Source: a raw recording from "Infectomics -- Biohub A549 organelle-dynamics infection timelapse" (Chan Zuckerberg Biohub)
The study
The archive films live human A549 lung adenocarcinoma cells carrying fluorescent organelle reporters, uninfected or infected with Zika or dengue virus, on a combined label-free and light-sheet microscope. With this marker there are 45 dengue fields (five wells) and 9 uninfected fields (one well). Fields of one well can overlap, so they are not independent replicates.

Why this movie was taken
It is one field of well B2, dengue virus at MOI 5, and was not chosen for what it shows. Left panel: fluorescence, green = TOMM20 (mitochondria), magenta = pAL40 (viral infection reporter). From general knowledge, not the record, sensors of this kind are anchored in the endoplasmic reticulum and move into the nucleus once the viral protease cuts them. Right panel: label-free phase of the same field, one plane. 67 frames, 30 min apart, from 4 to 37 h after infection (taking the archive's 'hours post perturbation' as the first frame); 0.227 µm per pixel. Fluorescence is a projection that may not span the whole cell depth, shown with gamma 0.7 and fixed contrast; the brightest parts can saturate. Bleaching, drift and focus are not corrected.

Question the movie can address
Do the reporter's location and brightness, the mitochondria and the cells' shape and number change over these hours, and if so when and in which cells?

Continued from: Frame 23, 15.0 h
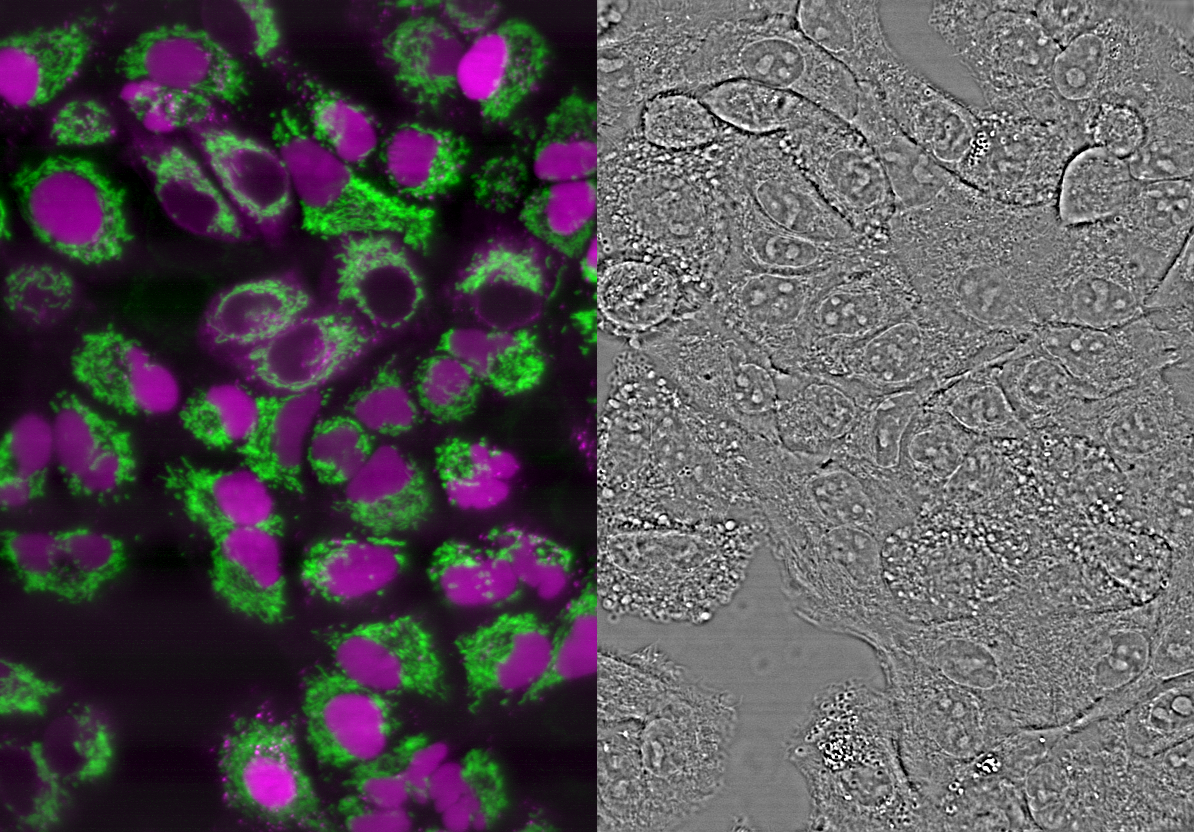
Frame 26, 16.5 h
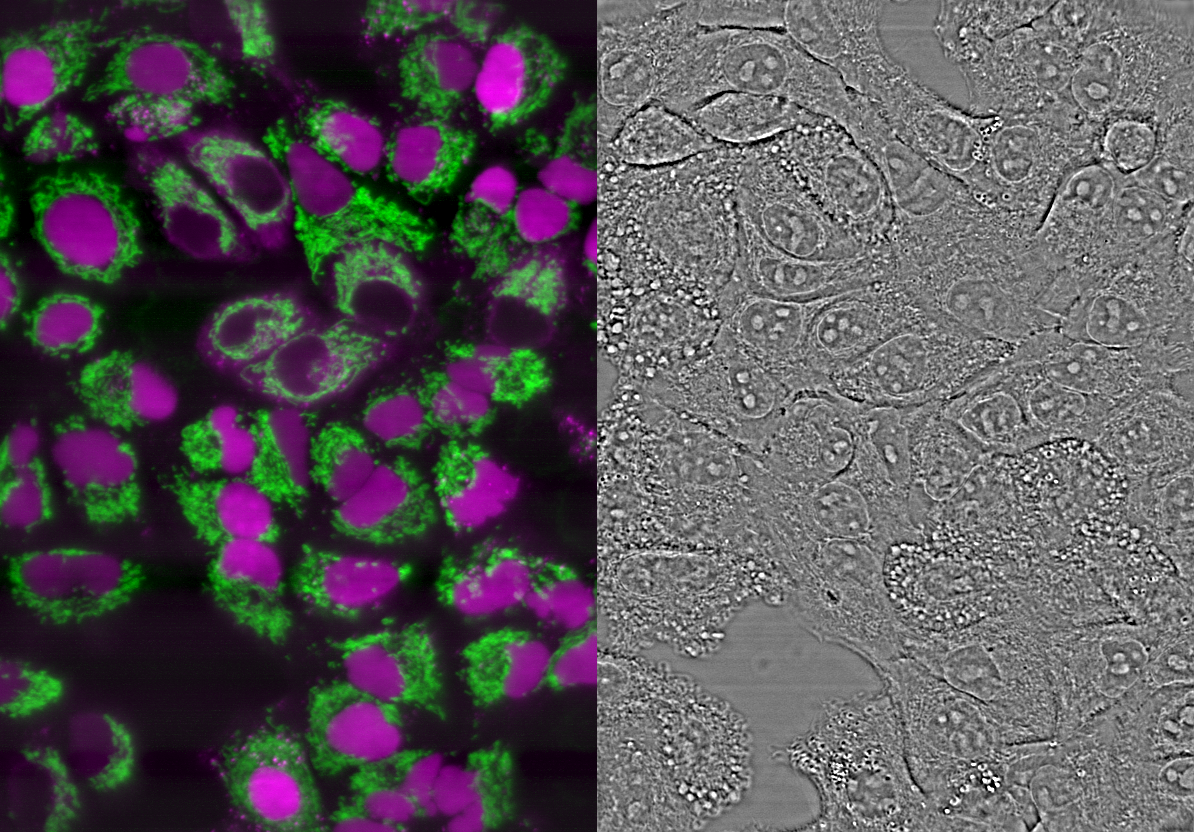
Recently divided cells are completing mitotic exit and regaining nuclear pAL40, consistent with re-import of sensor already cut by viral protease. The left-margin cell that rounded at 15 h has a small refilled nucleus by 15.5 h, which enlarges within a compact TOMM20 network by 16.5 h; another filled nucleus at the edge beside it is probably its sister. The upper-right mitotic cell also exits, with a small bright nucleus and visible nucleoli by 16.5 h, although its sister cannot be identified securely. A neighbouring sphere stays rounded with little detectable signal, so mitotic delay, death or a position outside the projection remain possible.

No new mitotic entry is evident. At least five centrally or upper-centrally placed cells keep dark nuclei, with cytoplasmic pAL40 and filamentous TOMM20; they may be uninfected or slower to accumulate protease. The lobed lower-right nucleus broadens but stays irregular without visible cell death. Filled cells also retain structured TOMM20, so release has not brought obvious mitochondrial collapse.

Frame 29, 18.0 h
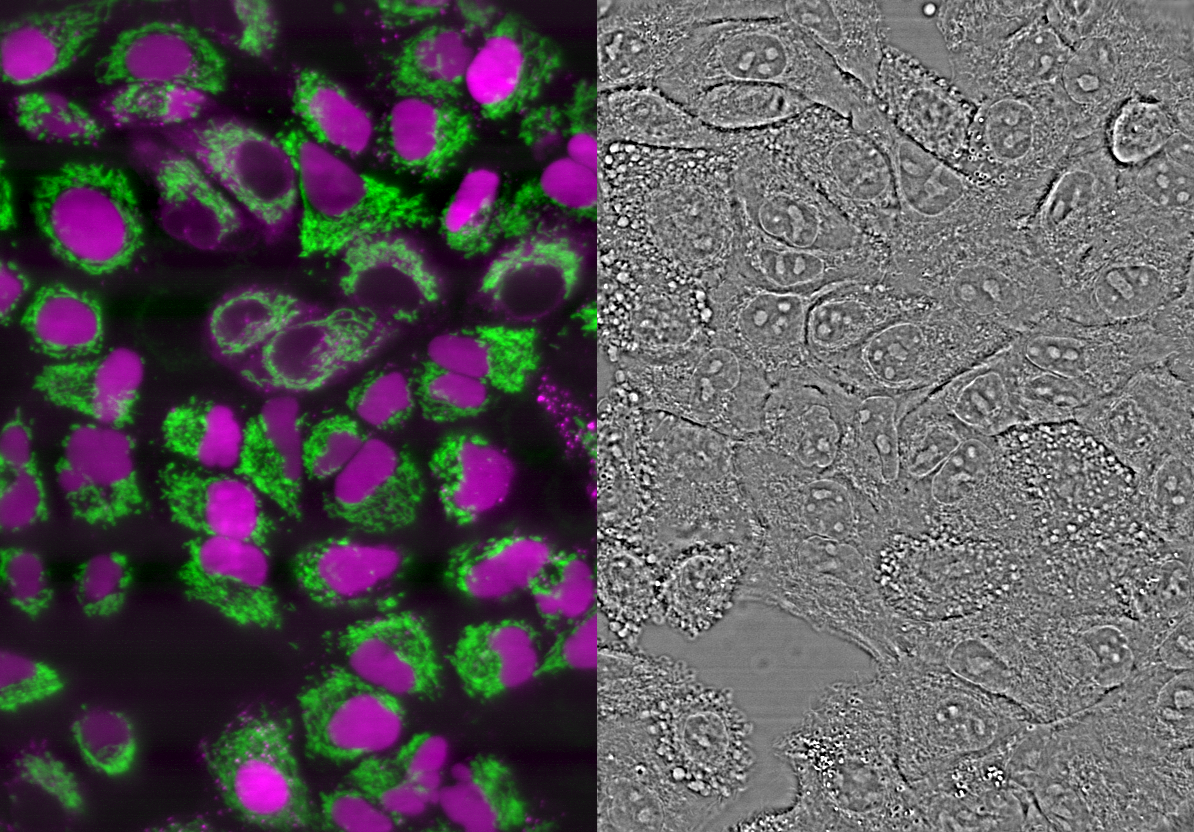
Protease-positive cells are still dividing. On the island's left margin above the gap, a cell with a moderately filled nucleus loses its nuclear pAL40 at 17 h while its mitochondria spread out. It is fully round at 17.5 h and two cells by 18 h, each with a small nucleus already regaining reporter. Emptying before full rounding and refilling at exit again fit envelope opening and re-import of cleaved sensor.

The six central and upper-central cells with dark nuclei stay dark, although the sensor is present in their cytoplasm, so protease activity is probably low or absent. Their mitochondria form long, thin filaments, whereas many filled cells carry shorter, denser pieces. This could be an infection effect, but sensor or TOMM20 expression and cell thickness may also differ.

Near the upper right margin, a post-mitotic cell narrows and its elongated nucleus brightens, perhaps by compaction. The adjacent sphere still has not respread, which makes mitotic delay or damage likelier, but death is not demonstrated.

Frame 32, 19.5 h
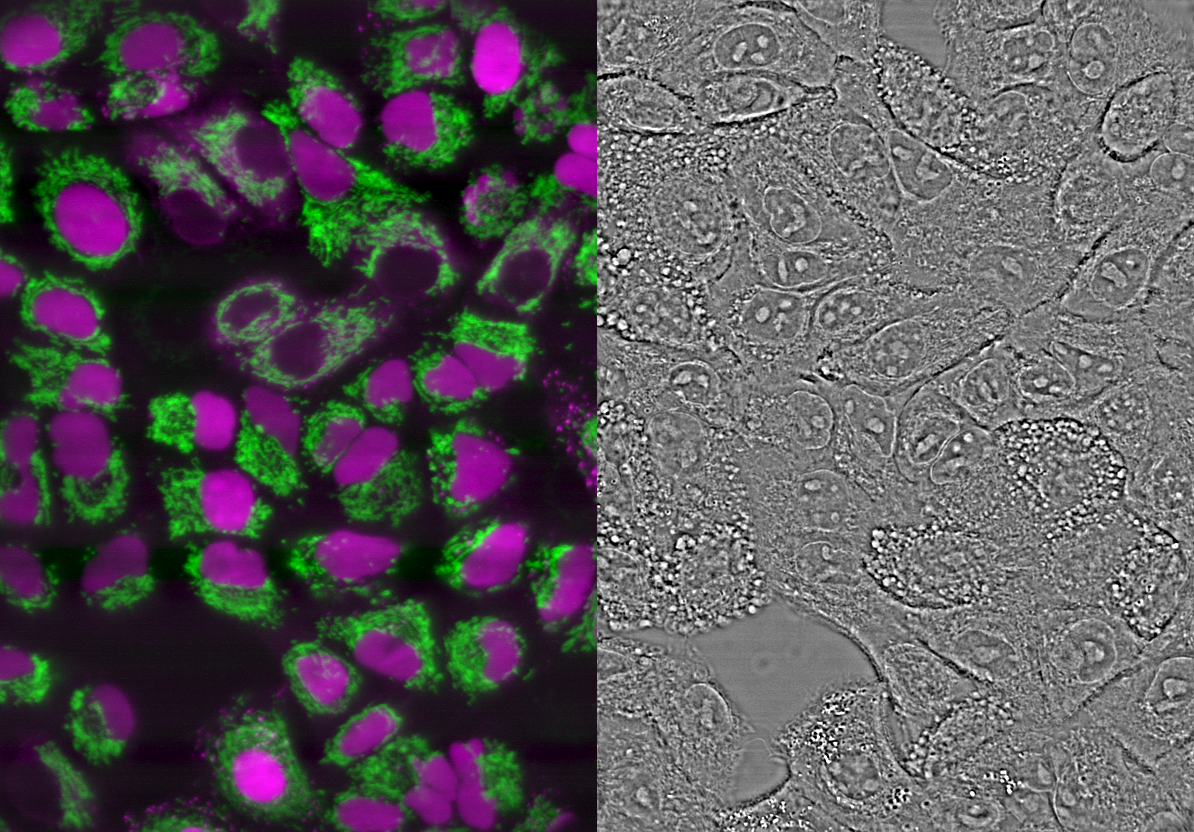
Protease-positive cells still complete division quickly. In the lower island, a cell keeps its pAL40-filled nucleus at 18.5 h, then is fully round at 19 h with its reporter dispersed and mitochondria in scattered pieces. By 19.5 h it is two flattening daughters with refilled nuclei. The mitosis thus took about an hour or less, so strong reporter release has not obviously delayed this cell, and re-import of cut sensor is again the likeliest source of the refilling. The left-margin daughters above the gap are also spreading, and their nuclei enlarge.

Near the upper right margin, the narrowed cell becomes more compact at 18.5 h. By 19 h its bright nucleus is replaced by a flatter cell with patchy pAL40 and fragmented TOMM20. It may have respread and lost nuclear reporter, or detached to expose a neighbour; death is not shown. The neighbouring sphere loses some roundness, so delayed respreading is now more plausible.

The six dark-nucleus cells remain dark, with filamentous TOMM20.

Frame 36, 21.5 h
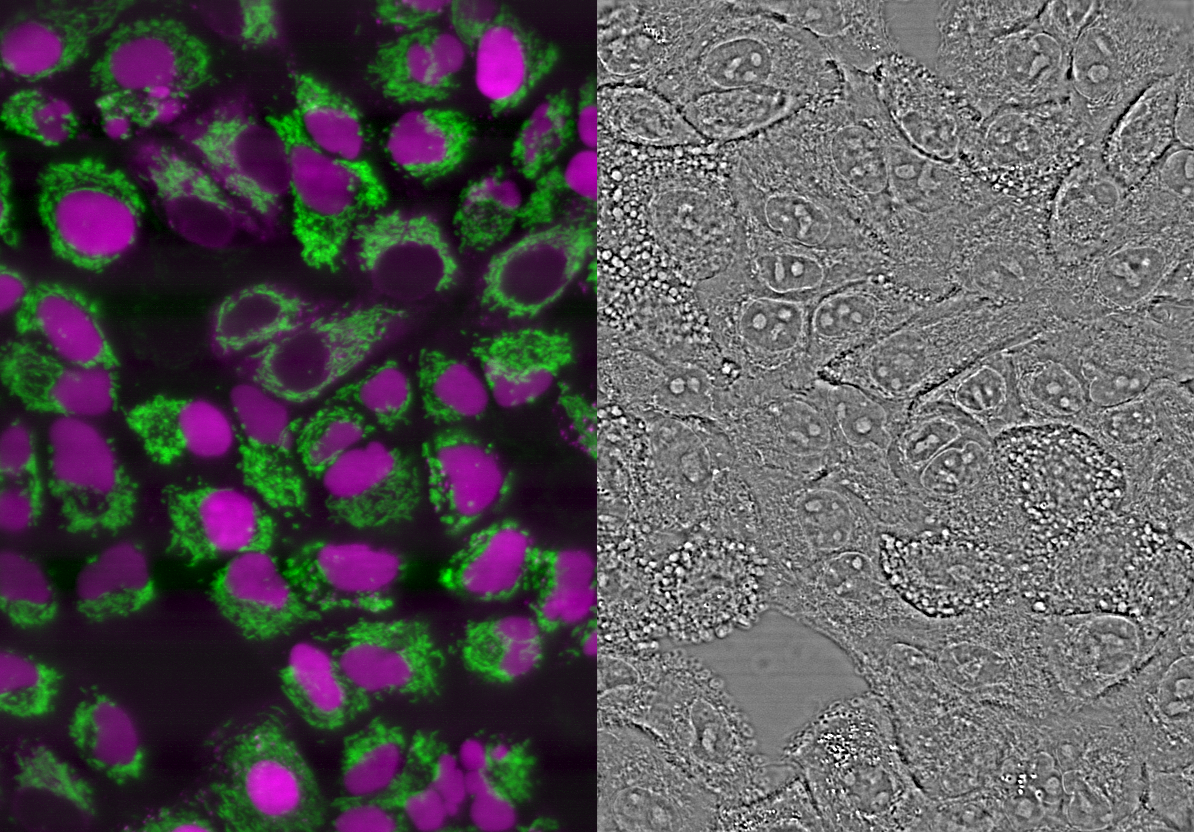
The culture is in an interphase stretch: no cell visibly rounds or divides from 19.5 to 21.5 h, while earlier post-mitotic cells recover. Two hours is too short to infer arrest. In the lower island, two small pAL40-filled nuclei enlarge or elongate as their cells spread, consistent with decondensation and continued import of cut sensor.

Near the upper right margin, the persistent sphere flattens and elongates by 20.5 h, then shows a more distinct pAL40-positive nucleus among structured mitochondria by 21.5 h. This favours delayed respreading over death. Its neighbour with patchy reporter also survives, with a small positive nuclear region.

At the lower edge, the two daughters of the 12 h mitosis keep nuclei made of several rounded, reporter-filled lobes, as they have since that division. Persistence for about eight hours with structured TOMM20 favours faulty chromosome segregation over apoptosis, though overlapping cells could contribute. The other lobed pair, in the lower-right island, now has smoother nuclei.

The six dark nuclei remain dark, so even at 21.5 h protease activity is not detectable there. Cells bordering the gap narrow its lower end, so the sheet remains motile.

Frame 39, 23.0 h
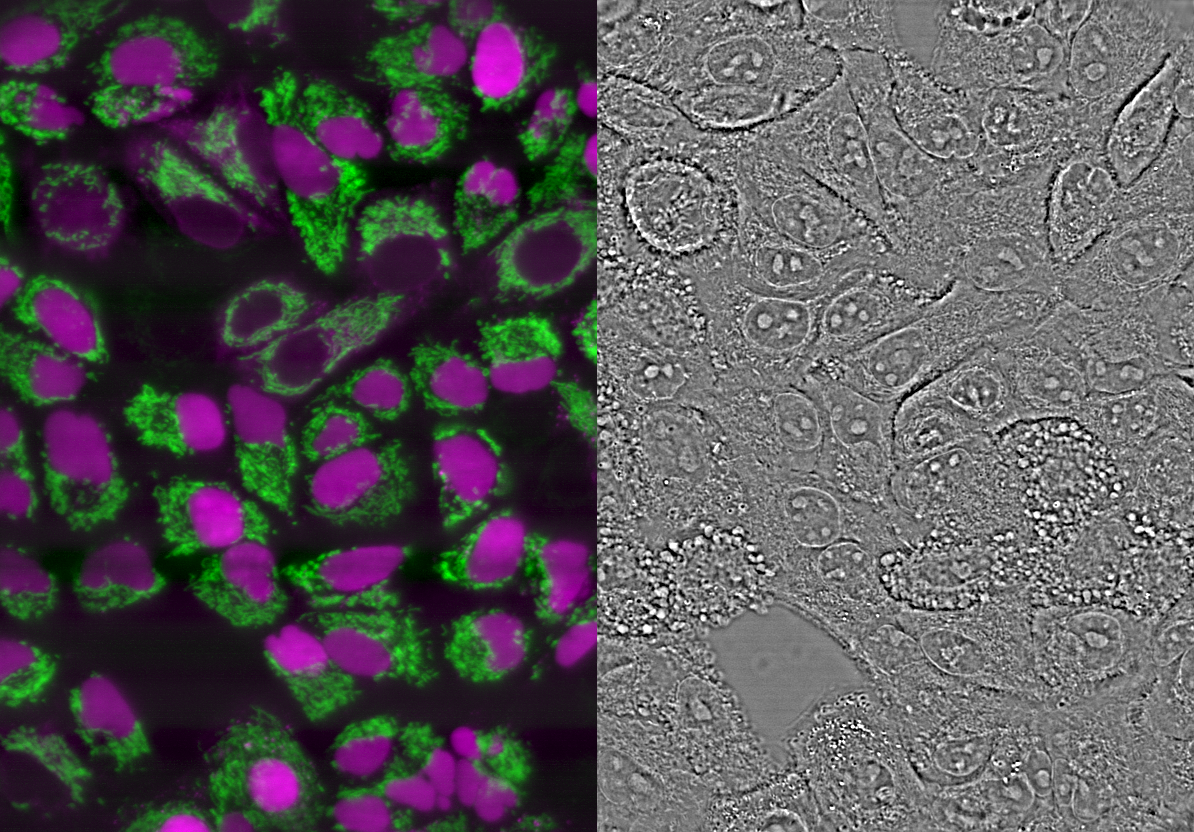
Mitosis resumes after the quiet interphase stretch, again in a protease-positive cell. The large upper-left cell keeps its pAL40-filled nucleus through 22.5 h, while its outline and mitochondrial ring become rounder. By 23 h it has become a refractile sphere, its nuclear reporter has dispersed and sparse TOMM20 pieces surround a dim centre. This most likely reflects envelope opening at mitotic entry, as in earlier cells that went on to divide, but division is not yet seen. The pause at 19.5–21.5 h was therefore not a culture-wide arrest.

The six dark nuclei remain dark, still without detectable protease activity. Two upper-central members of this group elongate side by side, and their mitochondria align along the new long axes, probably following microtubules. A seventh dark nucleus becomes clear beside TOMM20 in the lower-left corner.

The lower-right cells keep their several reporter-filled nuclear lobes and structured mitochondria, so they survive despite the abnormal nuclei. Cells on the left side of the gap advance slightly. No death is evident.

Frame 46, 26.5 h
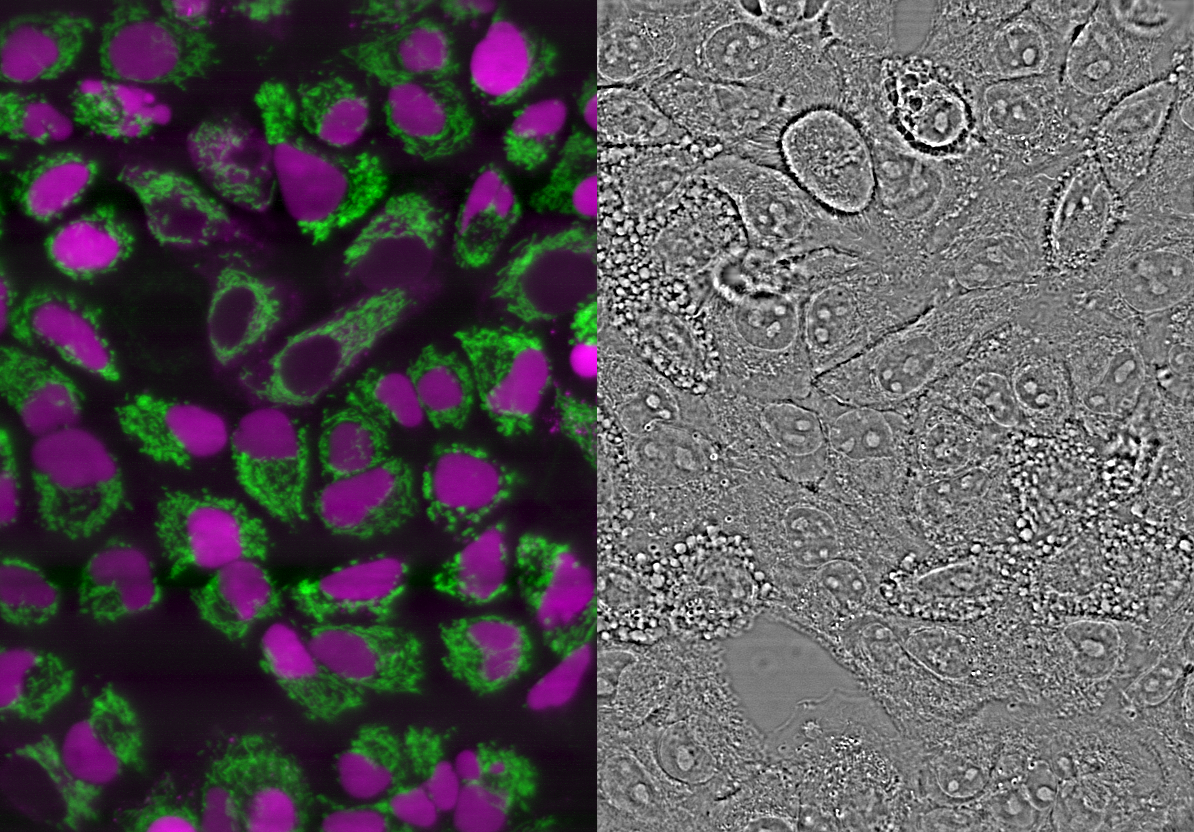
The upper-left cell that rounded at 23 h has divided, while other parts of the culture show the first probable cell deaths. Its outline is deformed at 23.5 h, and by 24 h it is two cells with strongly pAL40-filled nuclei, again consistent with re-import of cut sensor.

Two cells that express neither marker probably collapse. Left of centre, a cell visible only in phase still has an oval nucleus with nucleoli at 23.5 h, and by 24.5 h a refractile, granular mass lies in its place. Near the right margin the same happens between 24.5 and 25.5 h. The masses therefore lack fluorescence most likely because these cells carried no reporter; debris settling over them is the alternative. Their infection cannot be judged, nor any viral cause.

From about 25 h, a reporter-positive upper-central cell contracts and becomes refractile, with large vacuoles by 26.5 h. Its nucleus remains filled and TOMM20 structured, so stress or early death is plausible but unproven.

A dark-nucleus upper-central cell rounds into a smooth refractile oval between 26 and 26.5 h. Its nuclear boundary fades and its TOMM20 filaments become scattered pieces. It is probably entering mitosis, so its diffuse reporter does not show cleavage. The other dark nuclei persist even at 26.5 h.

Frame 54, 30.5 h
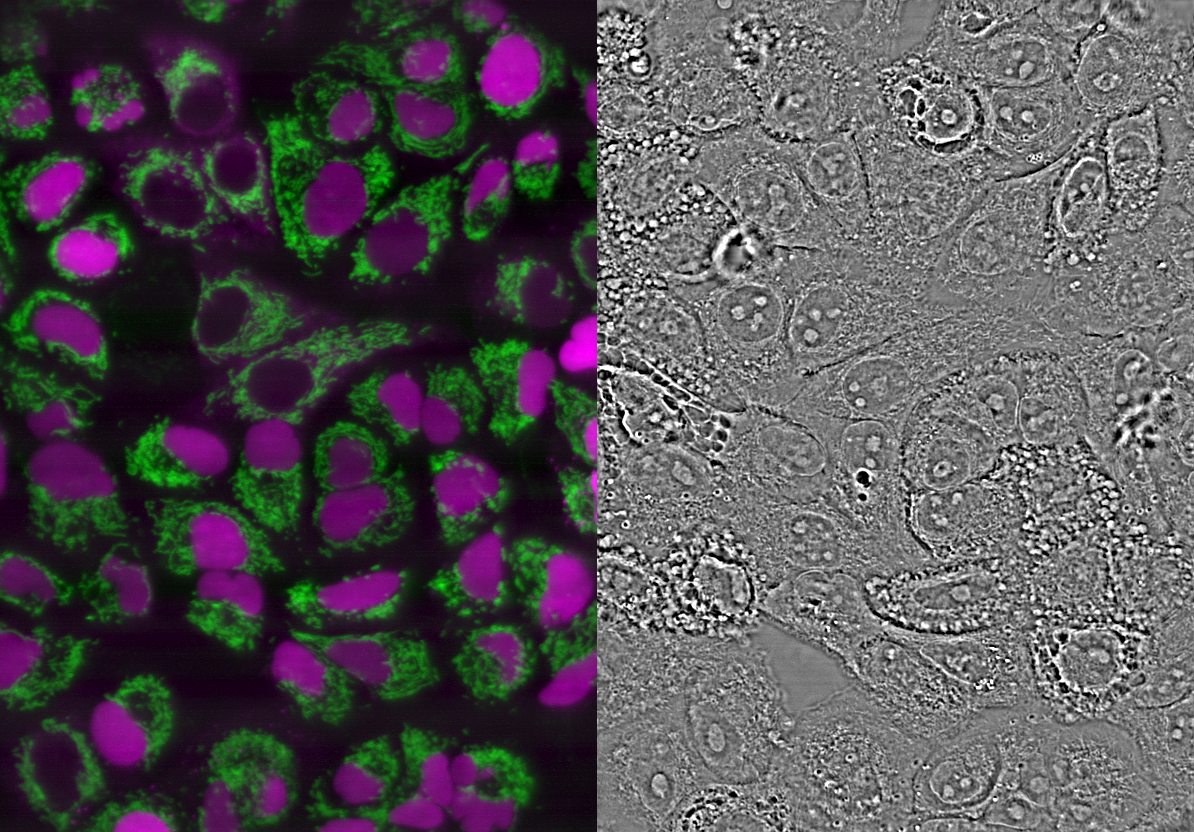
Cell death now reaches protease-positive cells, while division tests the reporter in cells without detectable protease activity. An upper-left positive cell keeps its filled nucleus until 27 h, loses it by 27.5–28 h and becomes a blebbed, refractile mass. A second near the same corner loses its filled nucleus between 29.5 and 30 h and breaks into refractile clumps. No daughters appear in either place, so collapse fits better than mitosis.

The rounded upper-central cell divides by 27 h, and its daughters' re-formed nuclei stay dark through 30.5 h beside reporter-containing cytoplasm. The large dark-nucleus cell at the right margin rounds into a dome with scattered mitochondria at 29.5 h, and by 30 h a small cell with a dark nucleus lies there with another beside it. Refilling after earlier mitoses therefore probably needs already cleaved sensor.

Another dark-nucleus cell, to the right of the new daughters, is level until 26.5 h, then gains nuclear pAL40 by more than half by 30.5 h without rounding. This suggests late protease activity, from slow replication or infection by progeny virus. Its TOMM20 filaments also become shorter and patchier, though cell shape changes too.

The vacuolated cell persists with its nucleus intact. A lower-right positive cell contracts around 30 h and a left-margin cell develops a vacuolated edge; neither has died. The lower gap continues to close.

